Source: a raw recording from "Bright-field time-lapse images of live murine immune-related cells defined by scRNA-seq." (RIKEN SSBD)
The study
Single live mouse cells were filmed in bright field, then isolated by an automated cell picker and profiled by single-cell RNA sequencing, which gave each cell its type. One set covers three cell lines (T cell, leukemia, hematopoietic progenitor), apparently imaged as a mixture (inferred from the file name); the other covers primary blood CD4+ T, CD8+ T and B cells.

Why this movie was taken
It is one of many single-cell recordings, collected to pair label-free images with sequencing-defined types; it was not chosen for any event. The cell was assigned to the T cell line. Greyscale transmitted light, Nikon Ti2-E, 20x objective, one focal plane; no reporter, so brightness is optical contrast and depends on focus. 30 frames, 1 min apart, 0 to 29 min. The field is a 32 x 32 µm crop, enlarged 4x to 0.08 µm per pixel, with fixed contrast and no frames dropped or averaged. The crop appears re-centred on the cell in each frame (inferred), so travel cannot be read and other objects may shift with the crop. Any other cell in view is of unknown type. No treatment is recorded; medium, temperature and substrate are unknown.

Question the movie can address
What do the cell's outline, size, internal texture and immediate surroundings do over 29 min, if anything changes?

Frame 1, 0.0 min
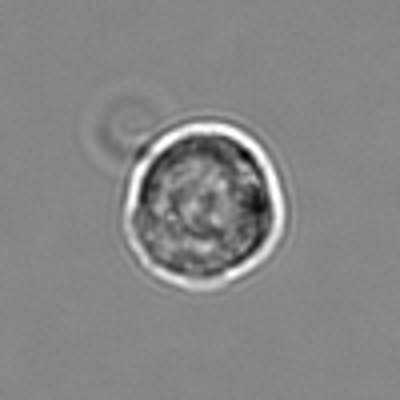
The subject is a single T-line lymphoid cell, a proliferating relative of the blood T cell. Cells of this kind typically have a large nucleus in a thin shell of cytoplasm holding mitochondria, vesicles and a centrosome. Beneath the plasma membrane, an actomyosin cortex under tension rounds the cell up when it is not adhering or crawling. Local cortical weakening lets blebs bulge out, while actin polymerisation drives ruffles or a leading edge. With no stimulus recorded, the half hour probes the cell's baseline behaviour: whether it holds its shape, polarises, divides or deteriorates.

At the start the cell is rounded and unpolarised, about 12 µm across, with no lamellipodium or uropod. Its continuous, refractile edge suggests an intact membrane, and gently flattened sides show that the cortex is not pulled into a perfect sphere. The grainy interior fits organelles over and around a nucleus whose boundary cannot be traced with confidence; denser patches along one flank may be clustered organelles. No cleavage furrow or obvious metaphase plate appears, so interphase is likely but unproven. A faint ringed body touches the cell's edge outside the focal plane; it could be a bleb, a shed vesicle or debris, and whether it stays attached will help decide.

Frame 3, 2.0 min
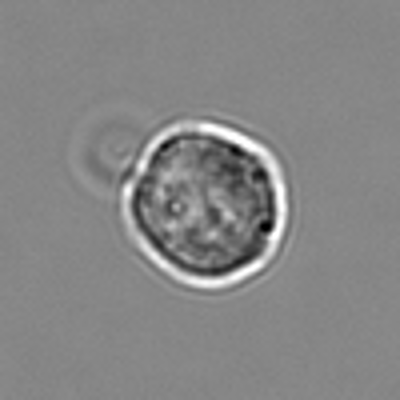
The cell is remodelling its outline without visibly growing, shrinking or polarising. Over two minutes its broad curves become more angular, with one side flattening and a shallow notch deepening beside the ringed body, while the overall diameter stays near 12 µm. Actomyosin tension that shifts from place to place around the cortex would probably do this, though a slight roll of the cell could also present a different profile.

The ringed body stays against the cell but shifts a short way around its margin, along with the notch. That makes contact or attachment more likely than chance overlap, but doesn't distinguish a bleb from a vesicle or debris.

Inside, a small ringed granule persists on the side nearest that body, while the dense patch on the opposite flank gives way to compact dark spots, one lying against the cortex by 2 min. Organelles may be moving or passing through focus; one-minute sampling cannot establish that these are the same structures. No furrow or leading edge has formed.

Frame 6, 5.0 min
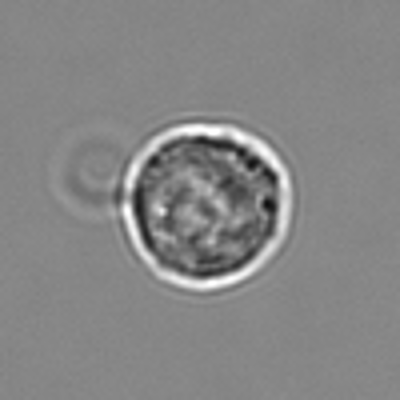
The cell deepens its deformation briefly, then relaxes into a rounder, still unpolarised shape at about the same diameter. At 3 min the flank opposite the ringed body is drawn slightly inward. By 4 min this is only a shallow dent, and by 5 min the outline is nearly circular and the notch beside the body is gone. Reversal within two minutes fits transient local cortical contraction followed by tension evening out, as a resting lymphoid cortex can do, and argues against a furrow or a committed leading edge.

The ringed body keeps sliding around the margin, by about 2 µm, at an unchanged distance from the cell's rim. A body that slides while held at a fixed spacing is probably attached, but the sliding weakens the idea of a bleb rooted at one fixed point. The dark spots on the opposite flank drift in the same rotational sense, so the cell may be turning a little, though their identity between frames is uncertain. The ringed granule is lost at 4 min, and a bright spot appears close to its place at 5 min, probably through vertical movement or a focus change rather than true loss.

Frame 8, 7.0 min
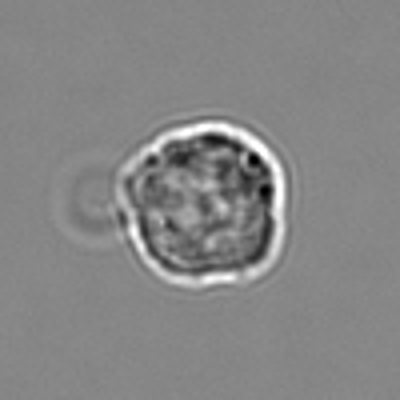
The cell resumes cortical remodelling, so the rounding at 5 min was a pause rather than a settled state. By 6 min a sharp notch forms beside the ringed body. By 7 min the outline is roughly five-sided, with a shallow dent in one flank and a blunt bulge just next to the body. Overall width is nearly unchanged, so contents are probably being redistributed by uneven actomyosin tension rather than the cell swelling. The bulge has a dimmer rim and little granular texture, as an early bleb or a small actin-driven protrusion might; one frame cannot separate these, and it is not yet a leading edge.

The ringed body moves farther around the margin, mostly in the first minute. The bright granule near it and one dark spot under the opposite cortex shift in the same rotational sense, modestly supporting a slow turn of the whole cell. A second dark spot barely moves, so internal rearrangement probably contributes too.

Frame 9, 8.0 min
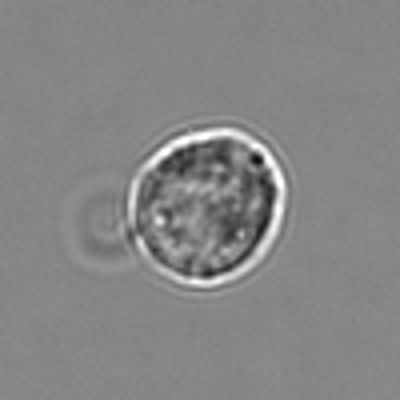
The cell cancels its latest deformation within a minute, returning to a smooth, unpolarised oval. The blunt bulge beside the ringed body is gone and the dented flank has filled out. The bulge therefore did not become a leading edge. Such rapid loss fits a bleb pulled back as actomyosin reassembles beneath it, or a short-lived actin protrusion, though a tilt of the cell could also hide it. With the 5 min rounding, this is the second relaxation, suggesting a cortex that fluctuates but restores its balance of tension. The cell shortens by almost 2 µm along the former bulge's axis and its projected area falls by about a tenth, probably more than the bulge alone held. Some cytoplasm may have gained height, and the thinner rim points to a focus change as well, so a volume change is not established.

The ringed body remains at the margin and slides almost 2 µm farther in its earlier direction. The bright granule does not follow, which weakens the idea of a rigid whole-cell turn. Only one of the two dark cortical spots remains distinct; with the focus shift, the other need not have dispersed.

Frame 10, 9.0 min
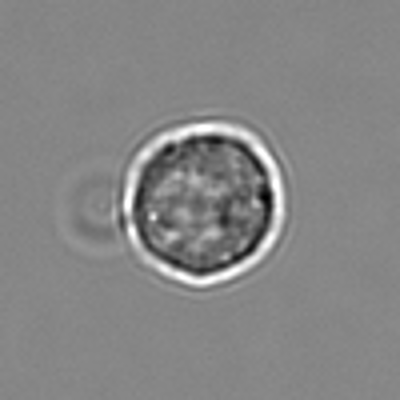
The cell stays unpolarised and rounds further, as it would if cortical tension were evening out around the periphery. The oval outline of 8 min becomes nearly circular except for one blunt corner about a quarter-turn from the ringed body. That corner could be where two flatter stretches of cortex meet; it has no ruffle or clear extension to make it a leading edge. The diameter remains about 12 to 13 µm, and the thicker rim probably reflects a change in focus or cell height, so swelling is not established.

The ringed body reverses its drift, sliding about 1 µm back around the margin while remaining beside the cell. It can therefore move both ways, as a tethered or adhering body might. The dark cortical spot that was prominent at 8 min is no longer distinct, and the prominent one now lies close to the second spot of 7 min, which had faded at 8 min. Two spots held near the cortex and changing focus explain this more simply than one spot travelling over 3 µm in a minute. The bright granule nearest the body barely moves, which argues further against a simple whole-cell turn in the image plane.

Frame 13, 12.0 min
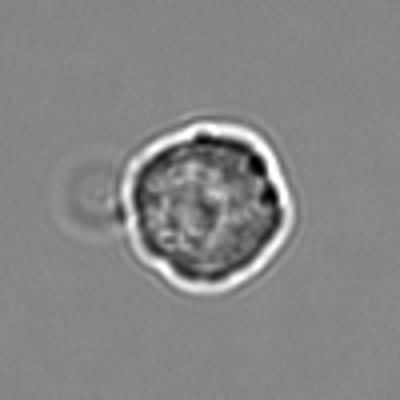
The cell leaves its second rounded phase and remodels its cortex at several places at once, still without polarising. The outline becomes mildly angular by 10 min and lozenge-like by 11 min, with a shallow dent in the flank away from the ringed body. By 12 min that dent has filled out, while a sharper notch appears on the body's side of the cell, a blunt corner on the opposite flank and a small peak elsewhere. Such scattered, shifting inward and outward changes fit uneven actomyosin contraction better than one growing leading edge, and no paired furrow suggests division. Width increases only slightly, so swelling is not established.

Dark material under the cortex opposite the body changes from a streak and a spot at 11 min to two compact spots at 12 min, perhaps organelles or folded membrane. The bright granule is lost by 10 min; a ringed granule near its old place at 12 min may be the same one, refocused. The ringed body stays at the margin, edging forward at 10 min and then sliding back, so that by 12 min it lies about 1 µm behind its 9 min position.

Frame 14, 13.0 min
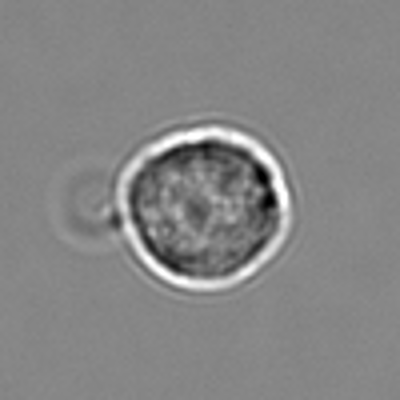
The cell again evens out its outline within a minute, the third such relaxation, and remains unpolarised. The sharp notch on the ringed body's side fills out, the small peak flattens and the opposite corner softens, leaving a smooth, slightly oval profile. Its margin advances slightly toward the body while its perpendicular width shrinks a little, so contents are probably being redistributed with no clear volume change. The notch's rapid loss fits a local actomyosin contraction letting go and argues against an early furrow.

The two compact dark spots under the far cortex stay almost in place as the outline smooths. Their persistence favours organelles or inclusions held near the cortex over membrane folds made by the latest deformation, but does not identify them. The ringed granule is no longer distinct; the interior texture has changed overall, so a focus shift is as likely as movement. The ringed body edges about half a micrometre the other way again, in its original sense, still touching or overlapping the cell.

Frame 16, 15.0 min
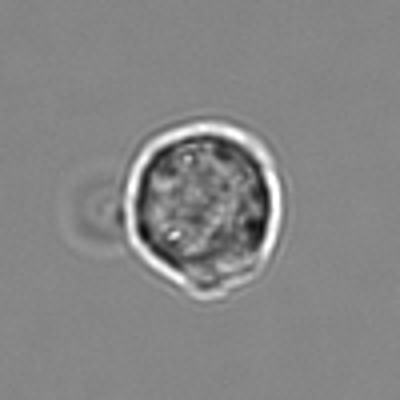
The cell makes its clearest polarised deformation so far, pushing out a granule-poor cap about a quarter-turn from the ringed body. At 14 min that margin only narrows to a blunt point. By 15 min it carries a cap roughly 6 µm wide, with a dim, stepped rim and a dark arc behind it. Meanwhile the cell narrows across and lengthens toward the cap, so contents are probably being squeezed that way rather than the cell swelling.

The cap could be a bleb, with the arc marking cortex left behind, but the uneven edge fits an actin-driven ruffle or several small blebs equally well. The arc could also be the boundary of the nucleus or organelle-rich cytoplasm. One frame does not make a lasting leading edge.

The most prominent dark spot lies about 2 µm nearer the cap by 15 min, if it is the same one. A bright granule reappears near the earlier ringed granule's position, supporting loss of focus rather than disappearance.

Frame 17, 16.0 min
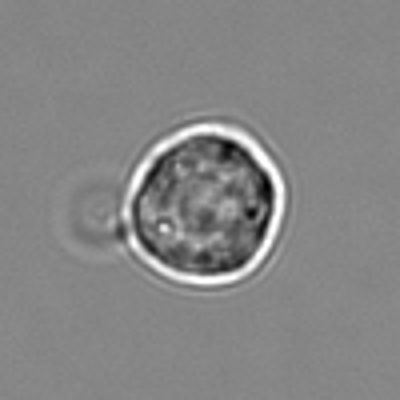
The cell retracts its granule-poor cap within a minute and returns to a rounded, unpolarised shape, so its clearest deformation so far was not a lasting leading edge. The cap site is now a smooth, continuously refractile margin with grainy, dark-patched cytoplasm just inside it. The cell shortens by about 1 µm along the former cap axis and widens slightly across it, as if contents were redistributed.

Such rapid, complete loss fits a bleb in which actomyosin reassembles under the membrane and pulls it back, although a collapsing ruffle could look similar. The dark arc vanishes with the cap, which favours a temporary boundary created by the protrusion over a fixed nuclear edge, unless it left focus.

The bright granule and the prominent dark spot each lie roughly 1 µm farther from the cap site, consistent with backflow if they are the same structures. A shallow dent on the flank opposite the ringed body shows that cortical tension remains uneven. The body stays beside the cell, drifting slightly farther around.

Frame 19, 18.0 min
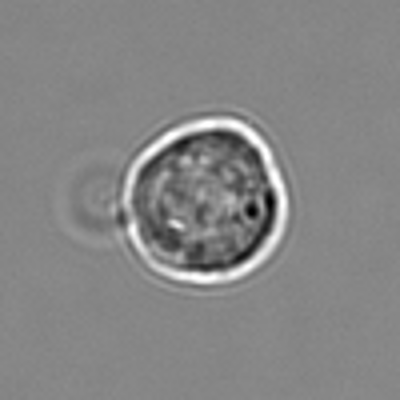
The cell finishes rounding after retracting its cap, then resumes cortical remodelling, still without polarising. At 17 min its outline is the roundest so far, its longest and shortest widths differing by only about 3%, with just a faint rise about a quarter-turn from the ringed body, so tension is probably almost even around the cortex. By 18 min that margin carries a rounded shoulder, set off by a distinct dent in the flank opposite the body, while the stretch on its other side flattens. Its continuous refractile edge and grainy interior lack the dim, granule-poor look of the earlier cap, so local actomyosin contraction displacing cytoplasm fits better than a new bleb. There is no paired furrow, and width stays near 13 µm.

The dark spot, the bright granule and the ringed body all shift in one rotational sense by 17 min, then partly or fully back by 18 min. Opposite sides moving in opposite directions suggests a small rocking of the cell, with the body probably adhering. Their unequal displacements still require internal rearrangement. The granule now looks elongated, perhaps two vesicles or one tilted inclusion. A second, small dark spot at 17 min gives way to a bright one almost in place at 18 min, perhaps one granule changing contrast with depth.

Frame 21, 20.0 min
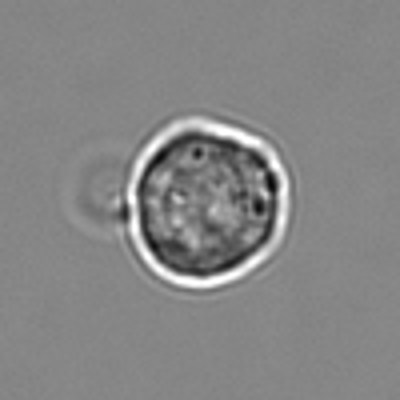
The cell keeps remodelling its cortex without polarising, and its deformation appears to pass along the margin rather than relax in place. The shoulder from 18 min becomes a narrow, coarsely textured corner at 19 min. By 20 min it has flattened, leaving a blunt peak nearer the ringed body's side and a flattened stretch where the shoulder stood. A contraction travelling around the actomyosin cortex could do this, as could separate contractions in succession. Width shrinks slightly as the perpendicular length grows, suggesting redistributed contents without clear volume change.

The prominent dark spot blurs to a streak at 19 min and is compact again near its old place at 20 min, so it probably tilted or left focus. The small dark spot seen at 17 min returns at 19 min almost exactly where it was, in place of the bright spot of 18 min, and by 20 min lies beneath the peak's cortex. A single granule that stays put and reverses contrast with depth explains this better than a newly formed one. The elongated bright granule and the cortical dark patch shift in opposite rotational senses, so the rocking suggested at 18 min does not continue as a simple whole-cell turn.

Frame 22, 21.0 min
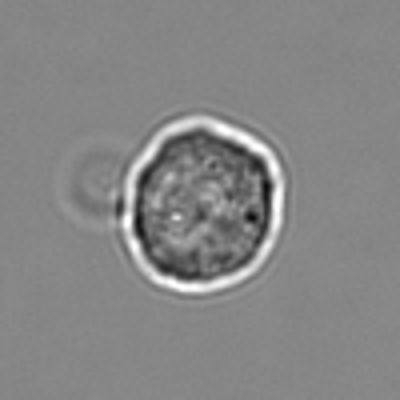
The cell holds its blunt peak for a second minute and sharpens it, still without polarising. The peak barely moves, while the flank between it and the ringed body draws inward, leaving the peak between two flattened stretches of cortex. Local actomyosin contraction on both sides could make such a corner, and its continuous refractile edge shows no dim, granule-poor cap like the one at 15 min. Because the peak stays put, the idea of a contraction travelling around the margin is weakened for this interval. The cell lengthens only slightly, so swelling is not established.

The prominent dark spot, the dark spot beneath the peak and the ringed body all shift in one rotational sense, the first and last by a little under 1 µm and the second, now faint and ringed, by about 1.5 µm if it is the same structure. A small turn of the cell with the body adhering would do this. The bright granules resolve to one compact spot which, if it is one of them refocused, lies the other way around the centre, so tilt or internal flow must contribute too.

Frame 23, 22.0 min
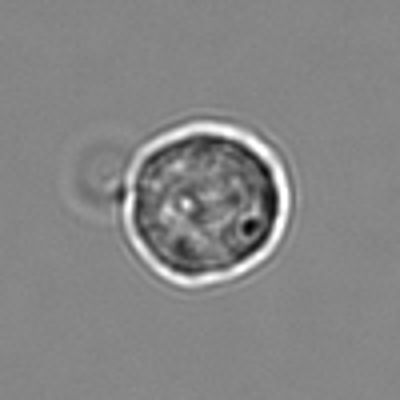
The cell relaxes its peak within a minute into a near-round outline, though less round than at 17 min, and remains unpolarised. The peak flattens to a low curve and the drawn-in flank beside the ringed body fills out. The cell shortens by about 1 µm along the peak's axis and widens slightly across it, as expected if local actomyosin contraction eased and cytoplasm flowed back. The margin opposite the peak now carries a small blunt corner beside a shallow dent, so cortical tension is still uneven, but no paired furrow forms.

The bright granule, the prominent dark spot and the ringed body's contact with the cell all shift by about 1 µm in one rotational sense. A small rocking with the body adhering would explain this, as at 17 min, but the unequal angles imply internal movement as well. The dark spot looks larger and ringed, probably through a change of depth rather than growth; the fainter spot beneath the peak is no longer distinct.

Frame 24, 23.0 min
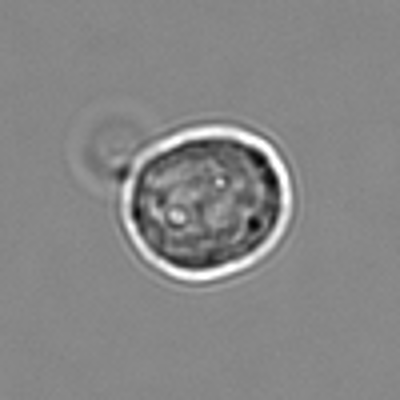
The cell passes from near-round to a smooth oval within a minute, so the rounding at 22 min was again only a pause, and it remains unpolarised. It narrows by roughly half a micrometre across and lengthens very slightly, while the flank beside the ringed body flattens and the opposite small corner and dent smooth out. Broad actomyosin tension redistributing the contents would explain this, although some cytoplasm may have gained height instead. Neither end carries a granule-poor cap or ruffle, and no furrow forms.

The ringed body and its contact with the cell move together by about 2 µm around the margin, while the bright granule shifts about 1 µm in the opposite rotational sense and the prominent dark spot barely moves. The body is therefore probably sliding or being carried by cortical flow, which weakens the whole-cell rocking proposed at 22 min for this interval. The granule now looks larger and ringed, and a second compact bright spot and separate dark cortical patches appear, perhaps organelles refocused rather than newly formed.

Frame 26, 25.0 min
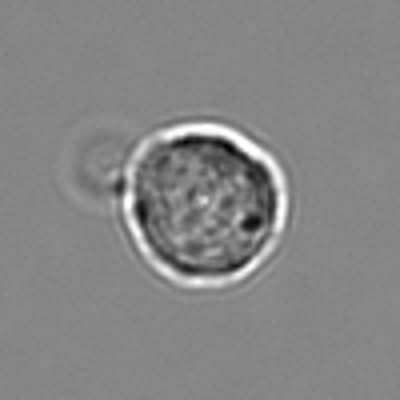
The cell rounds up from its oval by deforming first and relaxing later, and it still does not polarise. At 24 min the margin about a quarter-turn from the ringed body rises to a blunt peak, with a slight dent on the far side. By 25 min both have softened and length and width are nearly equal at about 13 µm. Shifting actomyosin tension would redistribute cytoplasm this way without swelling. A new shallow dent on the flank opposite the body shows that tension is still uneven, and no facing dent makes a furrow.

Beside the body, one stretch bulges smoothly and has a dimmer rim and no dark line beneath, perhaps an early bleb or a locally tilted edge.

The body stays nearly still until 24 min, then slides about 1.5 µm around the margin, while the prominent dark spot hardly moves. This again favours sliding or local cortical flow over whole-cell rotation. One central bright spot replaces two granules; with the texture now finer, focus or depth changes may explain this, and its identity is unresolved.

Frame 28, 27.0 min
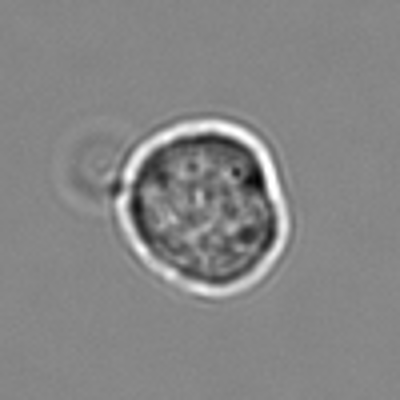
The cell abandons its rounding and remodels two margins in succession, still without polarising. By 26 min it lengthens by about 1 µm into a blunt corner opposite the earlier peak, with a small notch on the flank away from the ringed body. By 27 min the corner broadens and the notch is replaced by a shallower dent some 4 µm along the margin, above a rounded shoulder. Shifting actomyosin contraction would do this. Both widths now approach 14 µm, so the cell may have flattened slightly; a focus change or modest swelling is not excluded.

A small notch also forms at the body's contact by 27 min, roughly facing the dent. Both are shallow and no separated chromosomes are evident, so a division furrow is unlikely.

The suspected bleb at 25 min regains a continuous bright rim, so it was transient or a tilted edge. The prominent dark spot shifts about 1 µm toward the corner and blurs, probably through depth. A small ringed dark granule persists near the dent, where a dense cortical patch may be compacted cytoplasm.

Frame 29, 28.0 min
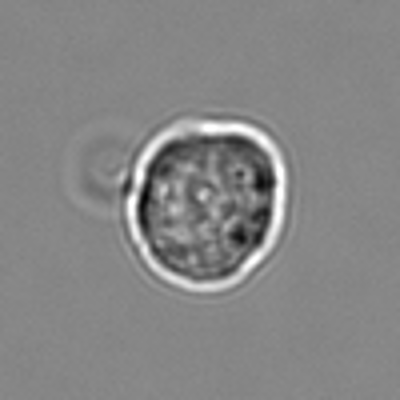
The cell releases its two facing indentations within a minute and draws into a smoother oval, still unpolarised. The dent on the far flank fills out and the notch at the ringed body softens, further weakening the case for a division furrow. Width across this axis falls by just over 1 µm while the perpendicular length barely changes, so the broadening at 27 min was not sustained swelling. Actomyosin tension probably redistributed the contents, some perhaps upward. A new flattened stretch forms near the prominent dark spot, and a short length of rim at the opposite end dims beside a slight step, perhaps a small bleb or a tilted edge.

The dense cortical patch and its neighbouring ringed granule persist as the dent fills, so the patch is less likely to be cytoplasm compacted by that dent; organelles are plausible. The prominent dark spot sharpens, probably refocused. The ringed body keeps its contact as the cell narrows, supporting adhesion without identifying it.

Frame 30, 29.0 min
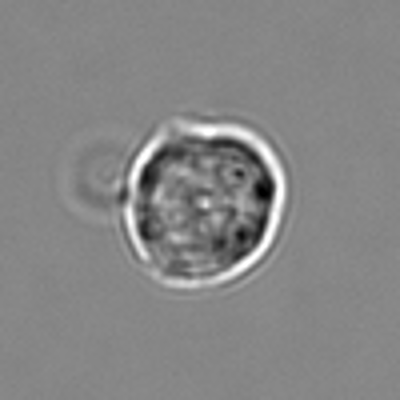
The cell stays slightly oval and sends out a small local protrusion, still without polarising. The dim, stepped rim from 28 min becomes a pointed peak roughly 1 µm high, which favours a real bleb or small actin-driven projection over a merely tilted edge. Meanwhile the flattened stretch near the prominent dark spot fills out with little change in length, fitting local redistribution under cortical tension rather than a full rounding. A second dim stretch opens in the rim past the body's contact, perhaps another early bleb or an edge out of focus.

The body's contact slides just under 1 µm around the margin, the dense cortical patch shifts by a similar amount in the opposite rotational sense, and the ringed dark granule and prominent dark spot barely move, again arguing against whole-cell rotation. The dense patch becomes more compact, and a second dark spot appears beside the prominent one, probably refocused.

Over 29 min the cell repeatedly deforms and recovers at roughly constant size, with no visible division, lasting leading edge or loss of integrity. That suggests an active but unpolarised cortex; the ringed body remains unidentified.

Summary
A lymphoid cell's shape depends on its membrane, a contractile actomyosin cortex and the cytoplasm they enclose. Locally uneven tension dents or peaks the outline, and evening-out restores it. This movie shows only the shape changes; the mechanism comes from other work.

This cell starts rounded and about 12 µm across, becomes angular by 2 min, and is nearly circular at 5 and 9 min. Between these pauses it forms notches, corners and brief bulges, and at 8 and 13 min it smooths into an oval. At 15 min it pushes out a granule-poor cap about 6 µm wide, which is gone at 16 min, as a retracting bleb or collapsing ruffle would be; by 17 min the outline is the roundest of the movie. A shoulder and a peak form and relax at 18–22 min, an oval appears at 23 min, and facing dents at 27 min release by 28 min. A small peak projects at 29 min.

Granules shift and change contrast throughout. A faint ringed body stays at the margin but slides back and forth around it. The cell neither divides nor polarises lastingly.

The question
The movie answers this partly. It is clear for outline: the cell repeatedly deforms and recovers within minutes (5, 9, 13, 15–17, 22, 27–28 min). Projected area varies by about 4% around its mean with no sustained trend, but one focal plane cannot measure volume. Texture is only partly answered: the interior stays grainy, with dark patches mostly on one flank, but depth changes blur granule identity, and one granule appears to switch between dark and bright almost in place (17–19 min). Nearby, the ringed body stays in apparent contact, its centre 8.4 ± 0.3 µm from the cell's, while its position around the margin changes. Re-centring prevents any reading of travel, and one cell cannot show what is typical of the type.

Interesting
1. The ringed body slides nearly 60° around the margin by 8 min, hovers there with small reversals until 17 min, returns about 40° by 24 min, then turns again by some 15° by 29 min. The constant spacing makes attachment likely: a free particle would be expected to wander off. A tethered vesicle, adherent debris or a slender-necked bleb carried by cortical flow or rocking could do this. The reversals are clear, the attachment probable, the identity unknown. Membrane dye, annexin V and z-stacks would test it.

2. Dark patches keep mostly to one flank, except around 18–19 min, although the outline never polarises. They do not follow the ringed body: the dark side keeps its direction while the body swings nearly 60°, so the body is not simply carried by rotation of the whole cell. Other cells filmed the same way are darker on different sides, which makes a fixed lighting bias unlikely. This could be hidden internal polarity, with organelles clustered near the centrosome. Confidence in the bias is moderate, in its meaning low. Mitochondrial, lipid-droplet and centrosome markers would identify the patches.

3. Deformations are short-lived: an outline resembles itself one minute later but not two minutes later. This could reflect pulsed contractility. Confidence in the turnover is high, in any rhythm low, because one-minute sampling is too coarse. In Arp3-depleted cytotoxic T cells, blebs expand in about 19 s and retract in about 32 s (PMC7028084), so a bleb here could come and go between frames, and the 15 min cap's disappearance by 16 min is compatible with one. Imaging every few seconds with F-actin and myosin reporters, with and without myosin or Arp2/3 inhibition, would test for pulses and separate blebs from ruffles.

